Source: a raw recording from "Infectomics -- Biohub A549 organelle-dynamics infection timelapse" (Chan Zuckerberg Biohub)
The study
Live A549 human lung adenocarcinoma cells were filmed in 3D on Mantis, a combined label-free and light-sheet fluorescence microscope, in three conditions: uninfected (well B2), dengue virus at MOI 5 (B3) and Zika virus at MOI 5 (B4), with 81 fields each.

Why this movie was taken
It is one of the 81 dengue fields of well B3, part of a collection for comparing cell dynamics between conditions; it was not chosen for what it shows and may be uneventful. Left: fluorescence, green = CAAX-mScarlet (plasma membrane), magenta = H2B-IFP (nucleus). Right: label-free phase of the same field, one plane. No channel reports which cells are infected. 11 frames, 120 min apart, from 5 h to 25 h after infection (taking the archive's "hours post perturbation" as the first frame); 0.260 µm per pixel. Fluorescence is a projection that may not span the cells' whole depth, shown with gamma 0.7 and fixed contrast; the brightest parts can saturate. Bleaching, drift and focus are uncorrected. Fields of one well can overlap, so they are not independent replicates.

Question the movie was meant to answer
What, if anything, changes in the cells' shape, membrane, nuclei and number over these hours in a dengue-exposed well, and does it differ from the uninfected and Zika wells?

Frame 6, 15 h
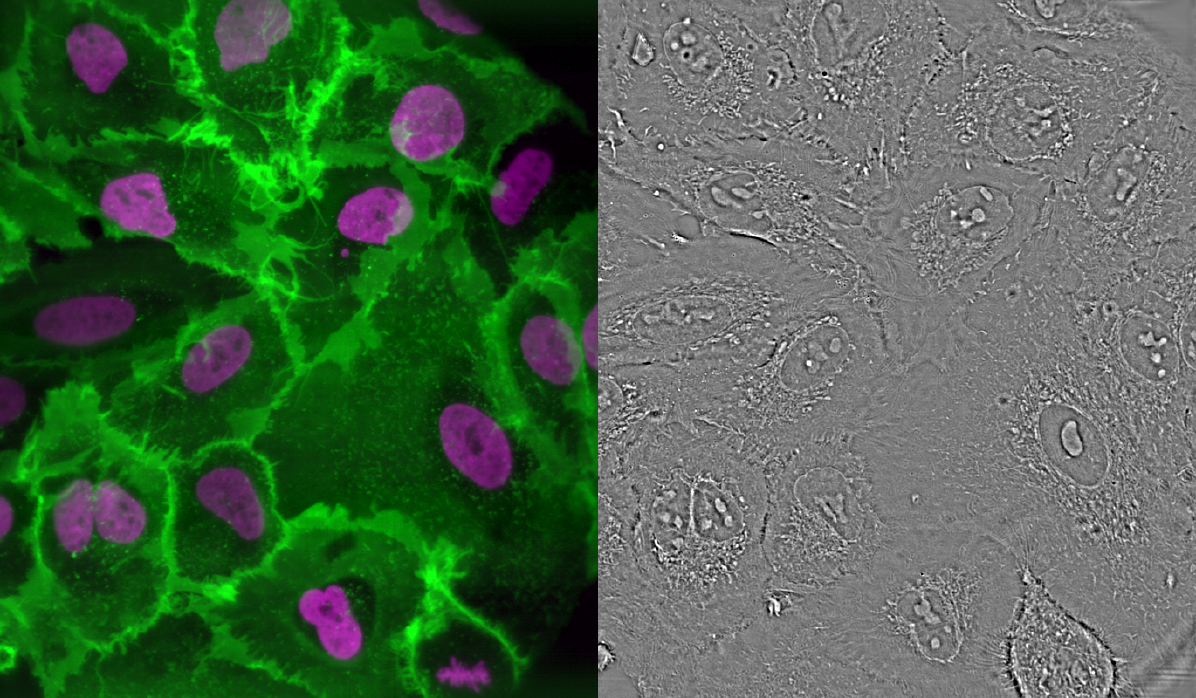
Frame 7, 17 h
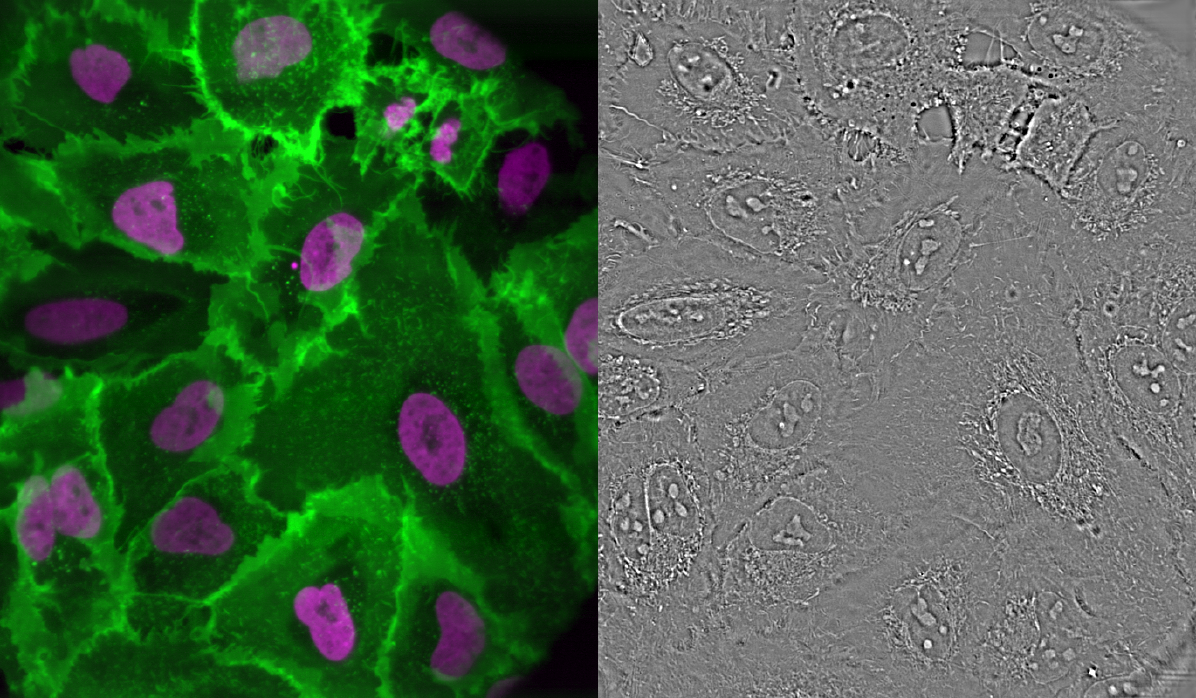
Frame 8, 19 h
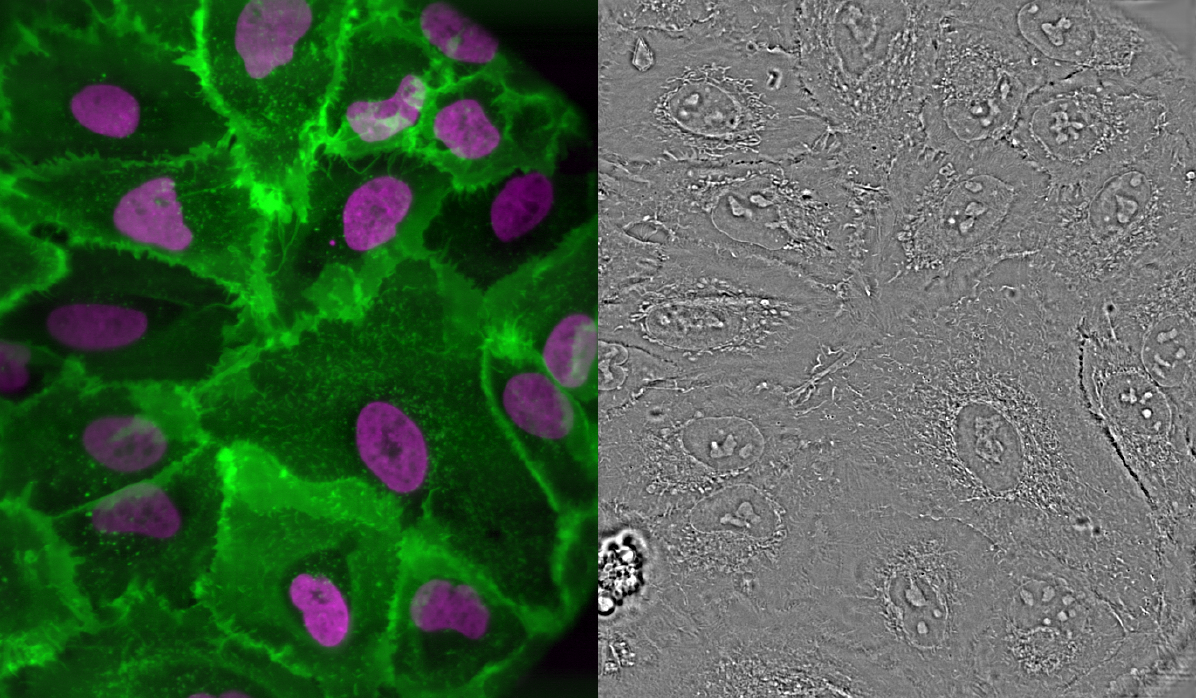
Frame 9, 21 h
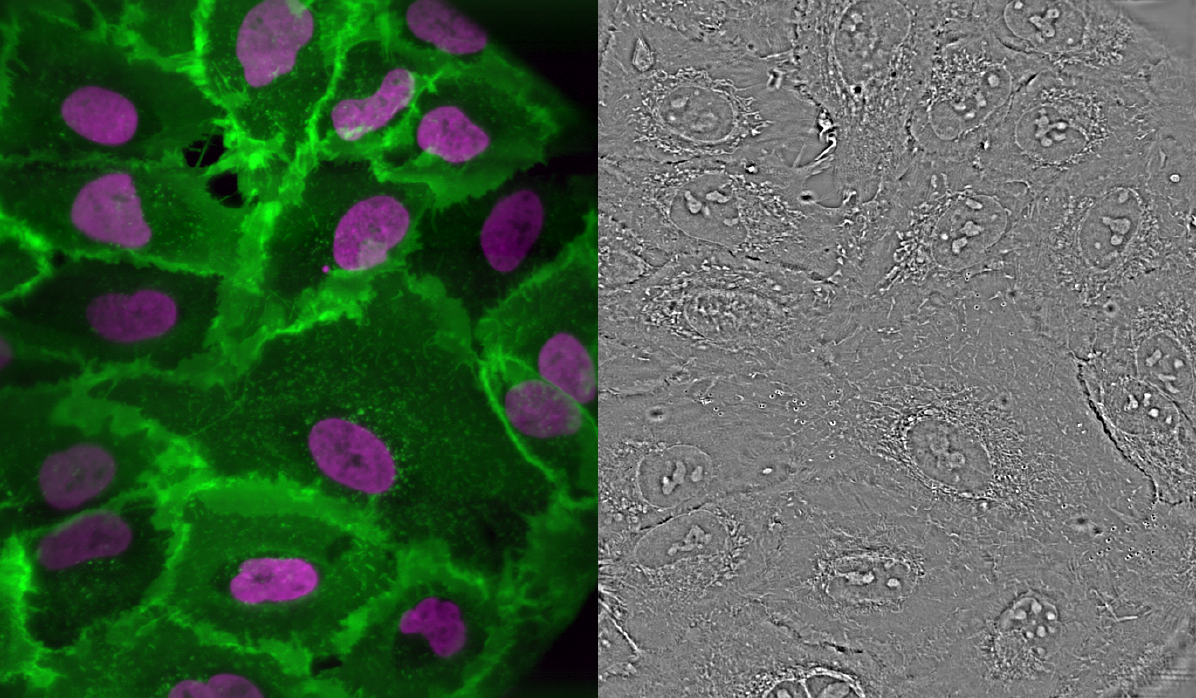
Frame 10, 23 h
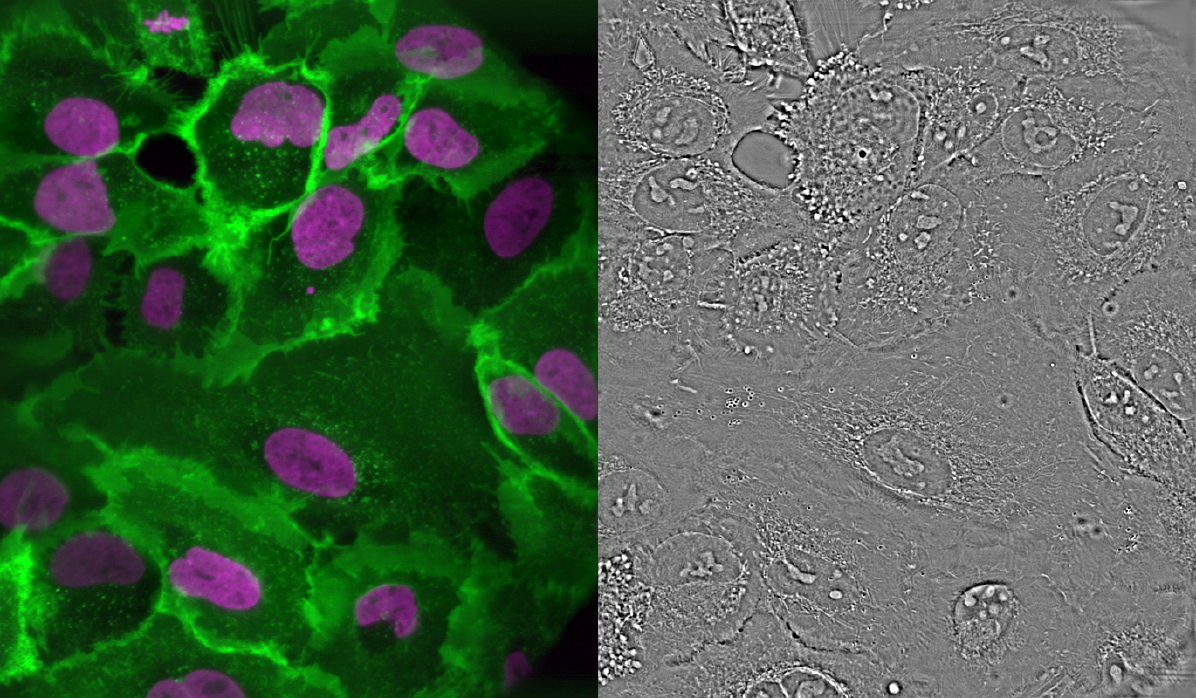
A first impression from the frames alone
The compact nucleolus becomes a loose reticulate patch six to eight hours before this cell dies. Frames: phase shows one sharply bounded nucleolar body through 15 h, a loose low-contrast patch from 17 h, and death between 23 and 25 h. Other nuclei in the same plane keep crisp nucleoli. Established knowledge: nucleolar disruption accompanies ribosomal stress and some viral infections. Inference: the change could be an early label-free sign of a cell committed to die, but this is one cell, and milder loosening occurs in an uninfected nucleus.

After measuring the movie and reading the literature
Nucleolus loosens hours before one cell dies
In one large cell of a dengue-exposed well the smooth bean-shaped nucleolus turned into a pale mesh within one two-hour interval and the cell died six to ten hours later, but none of six other dying or probably dying cells showed such a change, so it is not shown to be a sign of coming death or of infection.

The test this finding needs went against it as a general sign of death. Of seven dying or probably dying nuclei that could be looked back on, one, the case itself, lost its nucleolar contrast beforehand. Three others with long enough tracks kept theirs (ratios 0.99, 0.95, 1.23); of three short Zika tracks, one was pale throughout and two were ordinary. The decisive focus test, a z-stack, could not be run.

The observation itself holds. The nucleolus is where ribosomes are begun, and its form answers to transcription, cell cycle and stress. In one large cell of a dengue-exposed well, the nucleolus is a smooth bean from 5 to 15 h and a pale mesh from 17 to 23 h. Its phase contrast halves in one interval (30.9 to 15.3), the strongest sustained fall of 69 nuclei in six movies. By 25 h the nucleus is gone and blebbing remains lie beside its empty territory. The lead is 6-10 h.

Could the imaging have made it? Partly. Phase is one plane; at the step the nuclear rim dims (15.4 to 9.4) and the surrounding texture rises, so the plane may have moved or the cell flattened. But blurring the earlier image does not yield a mesh, and the rim recovers at 23 h while the nucleolus stays loose. The histone channel, a projection that may not span the whole nucleus, shows the nucleolar hole spreading from about 21 to 34 um2 at the same frame. This supports a real change only moderately: 7 of 272 steps are as large, the depth of the hole is unchanged, and its total area returns by 21 h.

Specificity is open. None of 45 nuclei still tracked at the last frame fell as far, but milder reticulation appears by eye in surviving cells of an uninfected and a Zika field. One event, chosen with its death known, cannot give a predictive value. Ordinary remodelling with coincident death, a stress tied to this death, and a plane shift all remain; the gains in nuclear area and histone total at the step are unremarkable. Whether this cell was infected is unknown, and two other dengue fields show no equal event.

The record has no paper. The nearest work I opened reports nucleolar disruption in Zika-infected neural cells, and disruption with apoptosis from dengue capsid in neurons; label-free unfolding and rapid disassembly are known with kinase inhibitors. What is left as new is one timed, label-free example. Scoring nuclei across all 243 fields, blind to fate and with the archived phase volumes, would settle focus and prediction.

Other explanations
1. Change of phase plane, tilt or flattening, 25%. For: one plane only; rim brightness falls and surrounding texture rises at the step. Against: simulated blur does not make a mesh; the H2B void spreads at the same frame; rim recovers at frame 10 while the nucleolus stays loose. In-plane blur is only a stand-in for true defocus; the z-stack is not available here.
2. Ordinary remodelling, 45%. For: milder mesh in uninfected and Zika survivors; the smooth single body may be the unusual state; nuclear area +8%, H2B total +15%. Against: those two steps are not remarkable (80 and 25 of 272 steps are as large or larger), and no survivor is as abrupt.
3. Failed entry into mitosis, low: no chromatin condensation or rounding in frames 7-10.
4. Stress or regulatory event tied to death, 30%; CDK9-type inhibition gives a similar look, not tested here. 
5. Direct dengue capsid or NS5 effect: untestable, no infection reporter; 0 of 2 other dengue fields.

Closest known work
Nearest: PMC5709411 (opened): Zika infection disrupts nucleoli in neural cells, and overexpressed dengue capsid reduces nucleolar NPM1 signal and territory and induces apoptosis in post-mitotic neurons. Same: flavivirus, nucleolus, death. Differs: stained, capsid transfected for dengue, overexpression effect (Zika capsid) limited in proliferating cells, no single-cell timing, not A549.
PMC11169520 (opened): label-free holographic imaging in HeLa; DRB and roscovitine unfold nucleoli and lower optical thickness, with live imaging. Same readout type; drugs, no virus.
PMC10723795 (opened): CDK9 inhibition disassembles the granular component within 2-3 h, live. Similar speed; drug.
PMC9302821 (abstract only): AAV2 and nucleolar reorganisation; other virus.
Left as new: a single label-free time course in a dengue-exposed A549 cell, with death timed, no mechanism.

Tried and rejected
Corrected from my first draft: the statement that the nuclear rim stays sharp (measured, it dims); the H2B void as strong independent proof (7 of 272 steps are as large, depth unchanged); and Zika track 38 as pale (its scores are ordinary; by eye it looked pale). Phase area and solidity by threshold were unstable once the nucleolus loosened. Drops in dengue 8004 track 11 (debris), dengue 2004 track 2 and uninfected 7003 track 14 (frame edge) were not used. H2B totals of merged or cut nuclei were excluded in a check. Fates were assigned by eye and not blind; the death of main track 1 and some Zika deaths are probable only. Few deaths were seen in the uninfected fields, so no comparison of wells.

